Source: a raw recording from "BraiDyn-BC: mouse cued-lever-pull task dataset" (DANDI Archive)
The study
25 mice were imaged across the dorsal cortex over 15 sessions while water-restricted and head-fixed, learning to pull a lever with the right forelimb within 1 s of a tone and hold it for water. Rest and anaesthetised sensory sessions were also recorded.

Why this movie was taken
It is one of many routine recordings, not chosen for its content: training day 12, awake female VG1-GC#127 (VGluT1-Cre::Ai162, 209 days old). GCaMP6s in excitatory neurons reports population calcium, not single cells, through intact skull. Olfactory bulbs are at top, visual cortex at bottom, left hemisphere on the left. Left panel: blue-excited fluorescence, fixed contrast. Right: blue minus violet dF/F against each pixel's 25th percentile in this clip, -9.7% (black) to +29.1% (white); some blood-flow signal remains on vessels. The clip is a 59.4 s excerpt, 199 frames, each averaging 9 raw frames (about 0.3 s), so fast events blur. Spatial scale is not recorded. Tones (0.2 s): 3.9 and 55.6 s (successful pulls), 35.8 s (pull too short). Water: 4.8 and 56.3 s. Pulling and licking also occur in bouts between trials; a load sensor tracked body movement.

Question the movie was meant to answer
How does activity across the dorsal cortex vary over time and between regions in relation to tones, lever pulls, licking, water and body movement?

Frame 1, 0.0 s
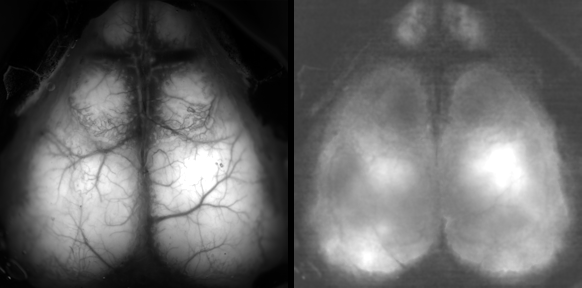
The excitatory neurons of this mouse's dorsal cortex are already active almost 4 s before the first tone. Glutamatergic cells carry GCaMP6s, which brightens as spiking and synaptic input raise calcium, so each patch reports thousands of cells and their neuropil. The view runs from the olfactory bulbs through frontal motor and limb somatosensory cortex to visual cortex. Each hemisphere mainly serves the opposite side of the body, and callosal axons link matching areas. By day 12, the experiment asks how these areas engage as a tone prompts a right-forelimb pull, then water and licking.

At this moment the mouse is touching the lick spout and pulling the lever without a cue, so movement is the likeliest reason that most of the cortex sits above its own lower-quartile level. A strong focus lies in right central cortex, probably limb somatosensory, with a somewhat weaker counterpart on the left. This asymmetry would fit movement or touch involving the left limbs more than the lever paw, though one frame cannot show that. Left posterior cortex, in or near visual areas, is also strongly active, and both bulbs are moderately raised, perhaps from sniffing. Medial frontal cortex is comparatively quiet. GCaMP6s decays slowly, so some signal may outlast activity from before the clip.

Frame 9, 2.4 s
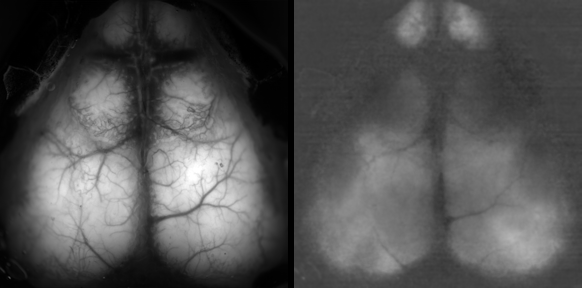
Movement-related activity winds down before any cue. Right limb somatosensory cortex stays at its peak to 0.6 s, then falls steadily to about 9% at 2.4 s, while neighbouring whisker cortex falls sooner. Left limb cortex holds near 20% until 1.8 s, so it outlasts the right before dropping too, and frontal cortex falls close to its lower-quartile level. Lick contacts end at 1.7 s and body movement drops from about 1.8 times to 0.2 times the session average, so the cortex is probably losing the drive that accompanied a bout of licking and movement. Calcium clearance and the slow unbinding of GCaMP6s would draw out the decline, and active suppression is not required.

The decline is uneven. Right posterior-lateral cortex, in or near visual areas, holds at 15-19% from 0.9 to 2.4 s, so it comes to stand out as a separate focus by 2.1 s because its surroundings fade, whereas left visual cortex drops to 9%. The olfactory bulbs brighten and stay high. Regional drive therefore differs, and the bulb signal could reflect continued sniffing. The midline veins flash at 0.6 and 1.5 s, each for about one frame, so these are probably tissue motion or blood signal.

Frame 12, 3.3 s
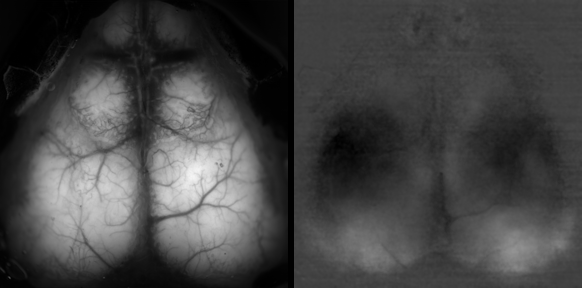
Somatosensory cortex falls unusually quiet in both hemispheres while visual cortex stays active, so the dorsal cortex splits into a silent centre and an engaged back just before the tone. Lateral limb and face or whisker territory sinks below its lower-quartile level, first and deepest on the left, then on the right by 3.3 s. The mouse has neither licked nor pulled since 1.7 s and its body movement is about 0.2 times average, so loss of movement-related and tactile input, probably with local inhibition, is the likely cause. The fluorescence falls equally before blood-flow correction, so blood signal contributes little.

Right lateral cortex, probably whisker area, still produces a brief focus at 2.7 s that shrinks at 3.0 s and is gone by 3.3 s, so the quieting follows one last local volley, perhaps a whisker movement. Both posterior foci persist as they slowly weaken, to about 8% on the left and 11% on the right. The olfactory bulbs lose their signal mostly between 3.0 and 3.3 s, perhaps as sniffing paused, though that is fast for GCaMP6s decay alone.

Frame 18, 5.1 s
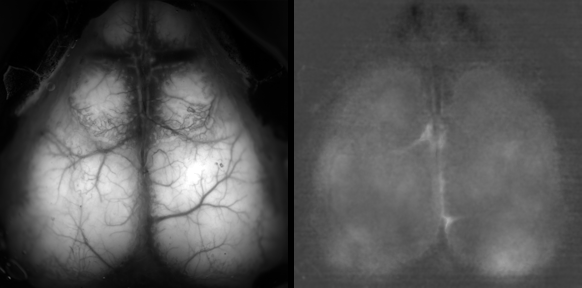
The cortex moves from bilateral somatosensory quiet into a cued pull and reward, with medial frontal cortex among the first areas to recover. The lateral trough still covers both sides at 3.6 s. From the tone at 3.9 s, paired medial frontal patches, probably secondary motor cortex, strengthen from about 2% to 4% by 4.5 s. That is before the first lick contact at 4.7 s and the lever bout recorded from 4.8 s, so it fits preparing the action. Lateral foci, probably whisker or face somatosensory cortex, emerge faintly on the right at 4.2 s and on both sides by 4.5 s, so orofacial movement may accompany it. Central limb cortex stays low until then, with no clear left-sided forelimb focus despite the right-paw pull.

At water delivery the signal lifts across both hemispheres, and limb cortex goes from about -3% at 4.5 s to 7-8% at 5.1 s. Licking and pulling begin in the same half second, so they probably drive much of this excitation, and a separate effect of water cannot be told apart. Midline veins brighten at the same time, so motion or blood signal may add to it. Right visual cortex stays active while the left weakens until 4.5 s; the bulbs fall below their lower-quartile level, lowest around 4.5 s.

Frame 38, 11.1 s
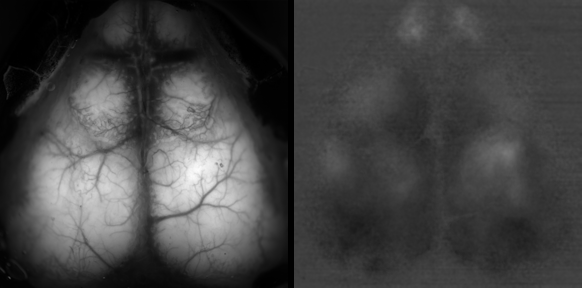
The reward-period excitation peaks near 5.7 s and declines within about 3 s, although the mouse goes on licking and pulling. Limb and trunk somatosensory cortex reaches about 12% on both sides at 5.7 s and holds near 8% to 7.2 s. Whisker and medial frontal cortex then surge a second time, at 7.2 s, with right visual cortex also raised. Licking, pulling, posture changes and arousal probably all contribute. The midline veins stay bright through 7.5 s, so movement or blood signal may inflate the rise.

By 8.1 s signal has dropped across both hemispheres, yet lick contacts and pulls are recorded throughout this interval. The decline is therefore not the end of a bout; fading arousal, weaker movements or adaptation of the response to water could explain it. Visual cortex sinks to its lower-quartile level by 8.7-9.0 s and below it from about 10.2 s, while the olfactory bulbs recover from 6 s and stay moderately high, perhaps with renewed sniffing. Paired lateral foci stand out at 9.9-10.2 s, and right limb cortex strengthens to about 6% at 10.8 s without a matching left rise, which continued right-paw pulling alone would not predict; left-sided movement or touch is possible.

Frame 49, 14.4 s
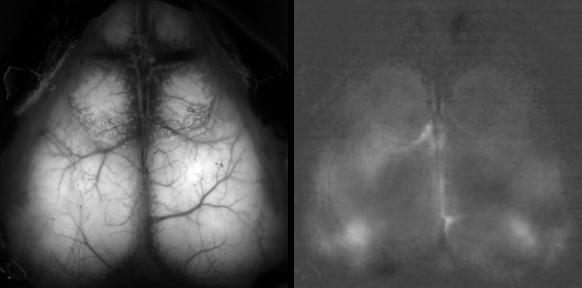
The cortex repeats the earlier sequence of somatosensory quiet followed by recovery, this time with no tone, and it follows the pause between two bouts of licking. Right limb cortex stays raised at 3-6% through 12.3 s, and paired anterolateral frontal areas, probably orofacial motor cortex, rise briefly at 11.7 s, near the end of the lick and lever bout at 12.2 s. Between 12.3 and 12.6 s visual cortex switches from suppressed to raised as signal lifts across both hemispheres. The midline veins stay dim then, so widespread excitation, perhaps an arousal change, is more likely than motion.

Limb and mouth somatosensory cortex then falls, slightly earlier on the right, into a deep bilateral trough at 13.5-13.8 s, in the gap without licks or pulls, while left visual cortex stays weakly active. Falling movement-related input, probably with local inhibition, fits. The bulbs again lose their signal alongside it, as before the first tone, hinting at a shared pause in sniffing and movement. Lick contacts return at 14.1 s, and by 14.4 s the trough has filled and paired posterior-lateral foci appear, probably higher visual areas. The midline veins brighten with this bout, so movement or blood signal may inflate the rebound.

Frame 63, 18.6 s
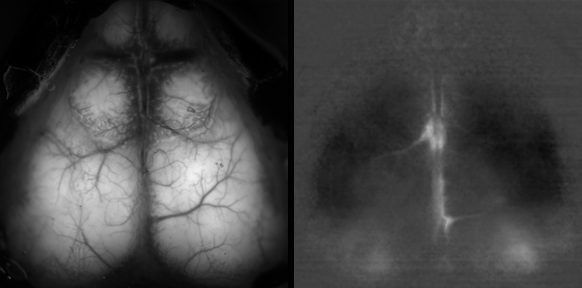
The cortex runs through another uncued cycle of broad excitation and then quiet, carried by a bout of licking (14.1-15.2 s) and then lever pulling (15.1-16.8 s). By 15.0 s frontal, lateral somatosensory and posterior-lateral visual areas are active on both sides, with left mouth cortex reaching about 21% at 15.3 s; by 15.9 s, as licking gives way to pulling, the emphasis has moved to limb and trunk somatosensory cortex, and visual activity has spread. Body movement then averages almost twice its session mean. This uncued rise is at least as large as the first one around water, so such excitation does not need reward.

The decline starts in front: frontal cortex drops below its lower-quartile level by 17.1 s, just after pulling stops, while the olfactory bulbs are brightest, so their loss of signal by 18.6 s lags the frontal fall and a single shared pause is less likely. Limb cortex fades next, lateral somatosensory cortex reaches a deep trough by 18.6 s, and right visual cortex stays near 10%. Uncorrected fluorescence also falls, so blood signal can only deepen this trough a little. The midline veins light up at 18.6 s, as the next licks begin, before the cortex has recovered, so they track movement better than cortical activity.

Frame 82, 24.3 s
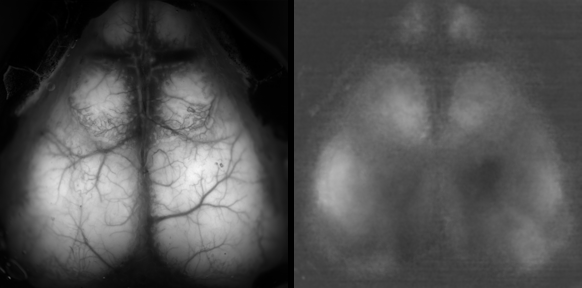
Excitatory activity changes from a brief broad rebound to a pattern that separates limb cortex from whisker and medial frontal cortex, all without a tone. The lateral trough fills by 19.5 s as frontal and somatosensory signal rises on both sides with a short bout of licking and pulling (18.6-19.8 s), and most of this is gone by 20.4 s. Once the mouse stops, a new trough forms from 20.7 s and centres on limb somatosensory cortex. Within it, at 21.6 s, lateral, probably whisker, cortex is active, more on the right, with paired medial frontal patches and strips beside the midline, probably retrosplenial cortex, that peak at 21.9 s. The strips lie outside the veins and lead the veins' brightest frame, so they are probably neural.

Licking resumes at 22.3 s, and the limb trough shrinks through 22.5 s as frontal activity spreads. Limb cortex becomes raised by 23.1 s and lasts longer on the left, to about 8% at 24.0 s, before whisker and medial frontal cortex surge together at 24.3 s, favouring the left. Other work finds that whisker motor cortex receives strong input from whisker sensory cortex and moves the whiskers on both sides (PMC5798595), so whisking is a plausible driver. The 21.6 s pairing occurs without licking or pulling, which weakens my earlier link between medial frontal activity and the pull.

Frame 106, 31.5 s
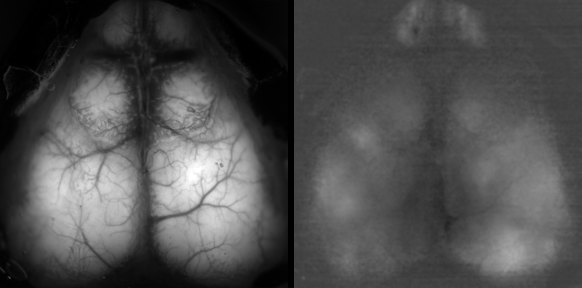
Whisker and medial frontal cortex reach one of their strongest bursts of the clip so far, then excitatory activity passes to limb somatosensory cortex, fades, and re-emerges in visual cortex, still without a tone. The burst peaks at 24.6 s, when left whisker cortex reaches about 26% and the right 17%, as a lever bout begins during continued licking, and most of it is gone by 25.2 s. By 25.5 s limb and anterolateral frontal areas are raised on both sides; whisker cortex falls below its lower-quartile level while medial frontal cortex subsides more slowly, to about that level by 26.1 s. A switch from whisking to pulling and licking could explain this. Limb activity outlasts the frontal rise and ends by about 29.1 s, a second after pulls and licks stop at 27.7-28.0 s.

The olfactory bulbs regain signal by 27.9 s and stay raised through this cortical quiet, so their drive is partly independent. A right visual focus appears at 28.8-29.1 s and climbs to about 19% at 30.0 s while the midline veins are dim and the mouse is not licking, so it is neural; eye movement or arousal could drive it. The left joins weakly from 30.3 s. As licking returns at 30.1 s, lateral somatosensory cortex recovers, with a small left focus, perhaps forelimb or mouth cortex.

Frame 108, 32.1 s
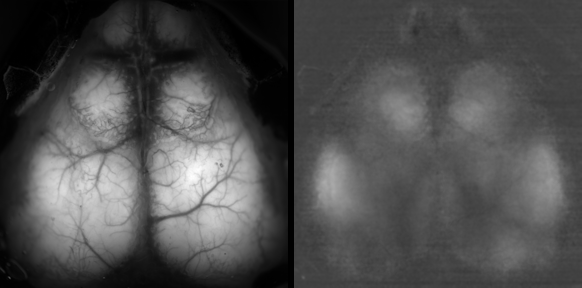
Whisker and medial frontal cortex fire together again in a brief, bilateral burst that coincides with a short lever pull (31.7-31.9 s) at the end of a licking bout, with no tone. Within one 0.3 s step, to 31.8 s, lateral, probably whisker, cortex rises to about 24% and paired medial frontal patches to about 20%, joined by weaker strips beside the midline, probably retrosplenial cortex. This repeats the 21.6 and 24.6 s groupings, strengthening the idea that these areas share drive, perhaps from whisking, movement or arousal; their order is too fast to resolve here.

About half of the signal has gone by 32.1 s, leaving distinct whisker and frontal foci, a fall about as fast as GCaMP6s would be expected to allow. The burst is nearly as large before blood-flow correction, so it is mainly neural even though a midline vein is briefly bright. Limb and mouth cortex join at the peak, at about 10-12% on both sides, so the earlier small left focus is absorbed into a broad rise; only visual cortex weakens. The bulbs lose signal only after the cortical peak, again out of step with cortex.

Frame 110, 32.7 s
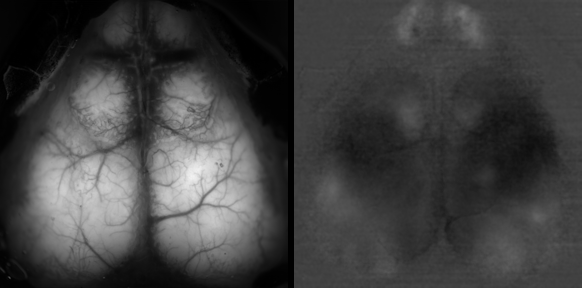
The whisker and medial frontal burst collapses within 0.6 s into another bilateral somatosensory trough, again uncued, as the mouse stops pulling (31.9 s) and licking (32.0 s). Excitatory signal is already low across most of the cortex at 32.4 s, and by 32.7 s limb and anterolateral, probably mouth, somatosensory cortex lies well below its lower-quartile level, deepest and widest on the right. Loss of movement-related drive, probably with local inhibition, fits this timing. The drop is at least as deep before blood-flow correction, so the correction does not create it.

The decline spares some areas: weak medial frontal foci remain, whisker activity shrinks to small posterior remnants, and right visual cortex stays slightly raised. A small right limb or trunk focus appears at 32.4 s and is fading by 32.7 s; it sits on the brightest baseline fluorescence, so local optics may exaggerate it. The olfactory bulbs rebound modestly, to about 3%, as cortex falls, perhaps with a sniff, which argues against the shared pause in sniffing and movement I suggested for earlier troughs.

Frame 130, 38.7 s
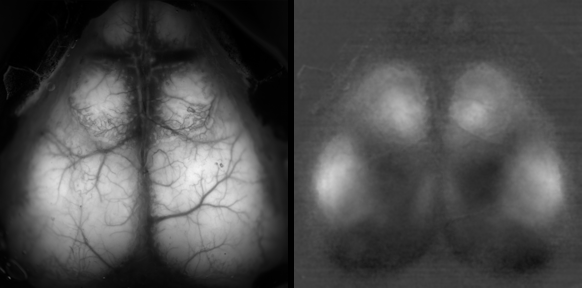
Excitatory activity goes through a failed trial whose response is short and confined to frontal and limb cortex. The somatosensory trough reaches the display floor on both sides by 33.3-33.9 s and fills by 34.8 s around a brief licking bout (34.0-34.4 s), while right whisker cortex stays active. Limb cortex sinks again before the cue. Whisker, medial frontal and retrosplenial areas are active together at 35.7 s, with limb cortex low and a sharp left visual focus. This frame overlaps the 35.8 s tone, so the state could precede the cue or include its first response.

As the mouse licks (36.3-37.1 s) and makes its too-short pull (36.5-37.1 s), that pattern gives way to paired frontal activity. Limb cortex then climbs from about -8% to 7% by 37.2 s on both sides, while whisker and visual cortex stay low. This rise ends by about 38.1 s, a second after the movements stop, lasting longest in left limb cortex, which would fit the right paw though one trial is weak evidence. The earlier rewarded response lasted longer, but so did its licking and pulling, so the difference does not isolate reward.

At 38.7 s whisker and frontal cortex surge while limb and visual cortex are low, without licks or pulls, perhaps with renewed whisking.

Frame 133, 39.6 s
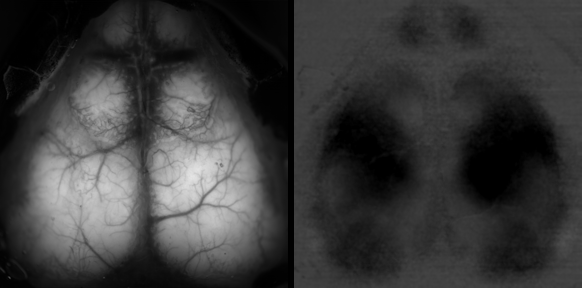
Whisker and medial frontal cortex end their burst together, and limb somatosensory cortex sinks into another deep bilateral trough. No licks or pulls have been recorded since 37.1 s, so the burst does not need either, and the trough again belongs to a pause between bouts. Excitatory activity holds through 39.0 s in whisker and frontal areas while the strips beside the midline, probably retrosplenial cortex, strengthen. Limb cortex is already falling then, so its quieting starts during the burst. By 39.3 s whisker and frontal signal has shrunk to weak cores, and by 39.6 s the trough has spread into anterolateral, probably mouth, cortex, widest on the right and below the display floor.

Fluorescence falls equally before blood-flow correction, so blood inflow is at most a small part of this trough. Reduced limb and mouth drive with local inhibition is more plausible. Others have seen mouth-related cortex dip just as whisker input excites other areas in mice trained to withhold licking (PMC8285666); whether the same happens here is a guess. The olfactory bulbs drop from 39.3 s alongside cortex this time, unlike their modest rebound at 32.7 s, so their coupling to cortex varies.

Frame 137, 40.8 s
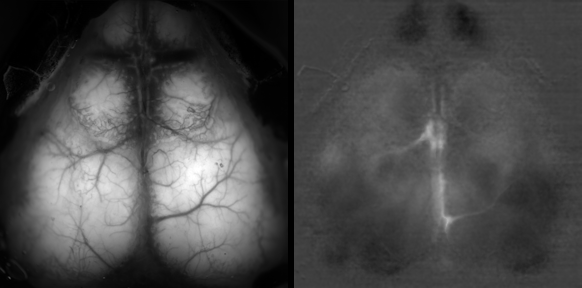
The somatosensory trough deepens once more and then largely fills within 0.6 s as licking (40.4 s) and lever pulling (40.5 s) resume, beginning with a one-sided focus in left lateral cortex. At 39.9 s the loss is deepest in limb and mouth cortex and extends into whisker territory on both sides, so the areas that had just burst fall too.

At 40.2 s excitatory neurons in left, probably whisker, cortex recover while the right stays deeply low, perhaps from right whisker movement or touch just before the bout. By 40.5 s both hemispheres have partly recovered, but midline veins and their tributaries brighten in the same step. Blood-flow correction removes several percent of the limb rise here, so its exact size is uncertain. It is not a uniform offset: by 40.8 s frontal and limb cortex rise modestly while visual and posterior-lateral cortex stay low. The left focus fades, with a weak patch farther forward. The olfactory bulbs stay low throughout, so they do not share this recovery.

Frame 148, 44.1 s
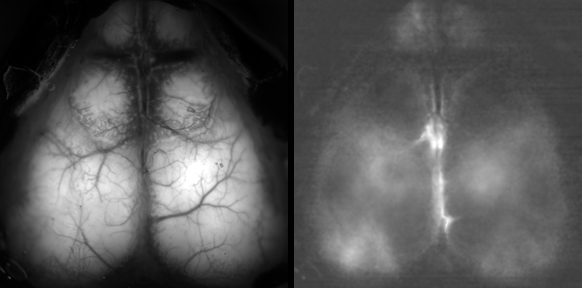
Excitatory activity shifts backward over these 3 s, from mouth and whisker territory to limb somatosensory and visual cortex, with no tone. At 41.4 s lateral foci on both sides and limb cortex are raised while the midline veins are dark, so the recovery I thought might be inflated at 40.5 s was at least partly neural. The lateral foci fade by 42.0 s, and frontal cortex drops below its lower-quartile level by 42.6 s, after licking and pulling stopped at about 41.1 s.

A new bout of licking and pulling begins at 42.7-42.8 s. Limb cortex, weakly active until then, strengthens to about 12-13% at 44.1 s, with a compact focus on the right and a broader rise on the left. Frontal cortex takes little part, so sensory feedback from limb movement or posture is a plausible driver. Left visual cortex is active at 41.4-42.3 s, fades, then returns strongly, while the right stays suppressed until about 43.5 s and recovers only moderately; unequal visual input or eye movement could explain this. Bright veins may inflate the 44.1 s peak. The olfactory bulbs recover only by 42.0 s, later than cortex.

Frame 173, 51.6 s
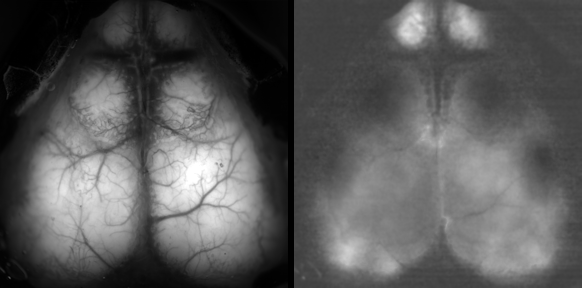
Excitatory activity settles into the most movement-rich stretch so far, in which visual cortex, limb somatosensory cortex and the olfactory bulbs stay active while lateral frontal cortex is mostly quiet. Visual cortex peaks on both sides at 45.3 s, strongest on the left, after pulling pauses, and it stays high as the midline veins go dark. The rise I thought veins might inflate at 44.1 s was therefore largely neural. Limb cortex dips in the same pause, to about 5% at 45.9 s, and recovers to 14-19% once pulling resumes at 46.1 s and continues to the end of this interval. Body movement runs two to three times average, so proprioceptive and tactile feedback probably sustains limb cortex. By 48.9 s the right visual signal exceeds the left, perhaps with gaze or visual input.

Frontal and lateral cortex join from 46.8 to 48.6 s, with licking at 46.6-48.2 s, although bright veins mean motion or blood signal may contribute. By 49.2 s licking has stopped while pulling goes on; frontal cortex has fallen and a lateral, probably whisker or mouth, trough appears, clearest on the right from 50.4 s. Limb cortex is spared, unlike in earlier troughs, which fits reduced orofacial drive with continued limb movement. The bulbs are strongest at 51.6 s, perhaps from sniffing, as weak medial frontal activity returns with licking.

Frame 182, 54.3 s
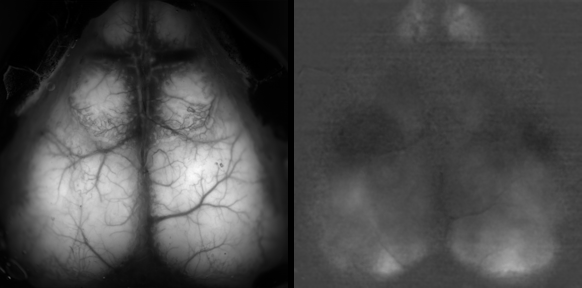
The long limb-and-visual state ends as limb somatosensory cortex quiets on both sides, leaving visual cortex as the main active region 1.3 s before the next tone. Pulling stops at 52.1 s and licking at 53.2 s, and body movement then falls from more than twice the average to well below it. Limb cortex holds its signal through 53.4 s, although the midline veins had dimmed by 52.2 s, so that activity was largely neural, and it declines only once the movements are over. The medial frontal return I noted at 51.6 s faded with the veins, so motion or blood signal may have inflated it.

By 54.0 s limb activity is fading and the lateral trough has spread forward, deepest on the right; at 54.3 s it is largest on the left, in probable mouth or forelimb cortex. Loss of orofacial and limb drive is the likely cause. The left posterior-lateral visual focus fades while a more medial left focus and broad right visual activity persist, perhaps reflecting changed visual input. A weak left focus, probably posterior whisker cortex, outlasts the limb decline.

The olfactory bulbs fall sharply only after 54.0 s. The pattern resembles the state before the first tone, but similar uncued troughs in other pauses argue against anticipation.

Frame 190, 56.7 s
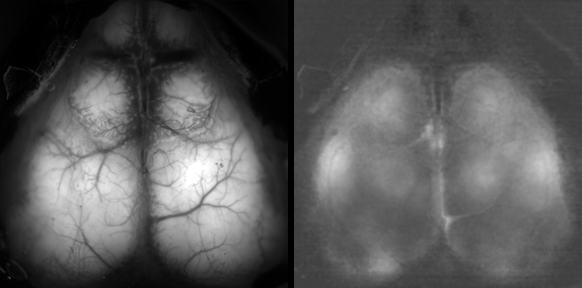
Excitatory neurons pass from a whisker and medial frontal burst, through a deep somatosensory trough, into a second rewarded pull. The burst starts at 54.6 s and peaks at 54.9 s, when no lick or pull is recorded and body movement is low, so it is linked to neither. By 55.2 s whisker and frontal areas are fading while limb and mouth cortex plunges on both sides, and the tone at 55.6 s finds the trough still deep. At 55.8 s it is shrinking on the right but broad on the left, with only a weak right medial frontal focus. Medial frontal cortex and right whisker cortex are up by 56.1 s, as licking and pulling begin at 56.2 s, so this rise is tied to the action as closely as to the cue.

By 56.4 s, around water delivery, whisker and medial frontal cortex are strongly active; by 56.7 s limb and wider frontal cortex have joined, with limb activity slightly stronger on the right. The limb rise, of about 18%, is no larger than the uncued licking bout at 14-15 s produced, so licking and pulling can account for it and a reward effect is not separable. Bright veins and skull-edge outlines show that movement contributes. Right visual activity fades before the tone while a small left focus persists. The bulbs are suppressed by 55.2 s and only partly recover.

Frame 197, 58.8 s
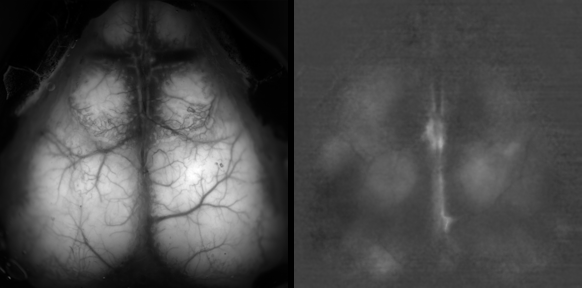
The second response around water breaks up by region, as whisker and frontal excitation fades before limb somatosensory cortex, while licking and pulling continue. At 57.0 s the midline veins nearly vanish while cortex stays broadly active, so the rise whose movement contribution I stressed at 56.7 s is largely neural. The olfactory bulbs dip sharply in that frame, then return to near their lower-quartile level by 58.2 s, perhaps as sniffing changed during licking.

Right whisker cortex fades from 57.3 s and is low by 58.2 s. Left lateral and frontal cortex lasts longer, which could reflect right-sided mouth or forelimb input. By 58.2 s paired limb areas stand out, the right one joined by an anterolateral extension, probably forelimb or mouth cortex; feedback from the limbs could sustain them. All are weaker by 58.8 s.

The limb phase repeats the first reward, but this response fades somewhat sooner and engages visual cortex less, apart from a persistent left focus. Both responses decline within about 3 s of water although the licking and pulling bouts go on, so the duration of movement does not set their length. Onset of the action, arousal, or adaptation could matter more.

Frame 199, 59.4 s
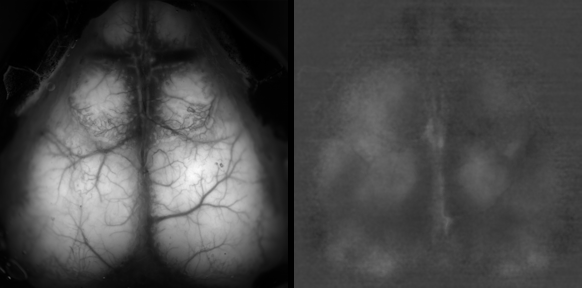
The cortex ends the clip in a weak, fairly stable state about 3 s after water, with limb somatosensory cortex still modestly active on both sides and visual cortex faintly raised, while the mouse is still licking and pulling. The paired limb foci hardly change when the midline veins dim sharply at 59.1 s, so this remaining signal is probably neural, and the limb phase lasts longer than my 58.8 s note implied. By 59.4 s the right focus is fading, and its anterolateral extension, probably forelimb or mouth cortex, weakens. Left mouth and lateral frontal cortex stays diffusely raised, which may reflect continuing right-sided mouth or forelimb activity.

Right visual cortex gains small posterior foci by 59.4 s, joining the persistent left one, perhaps as gaze or visual input changes. The medial olfactory bulbs dip slightly, again out of step with cortex. No deep somatosensory trough follows the reward before recording stops. The deepest earlier troughs came in pauses between bouts, so its absence here fits continued movement, which now drives cortex only weakly.

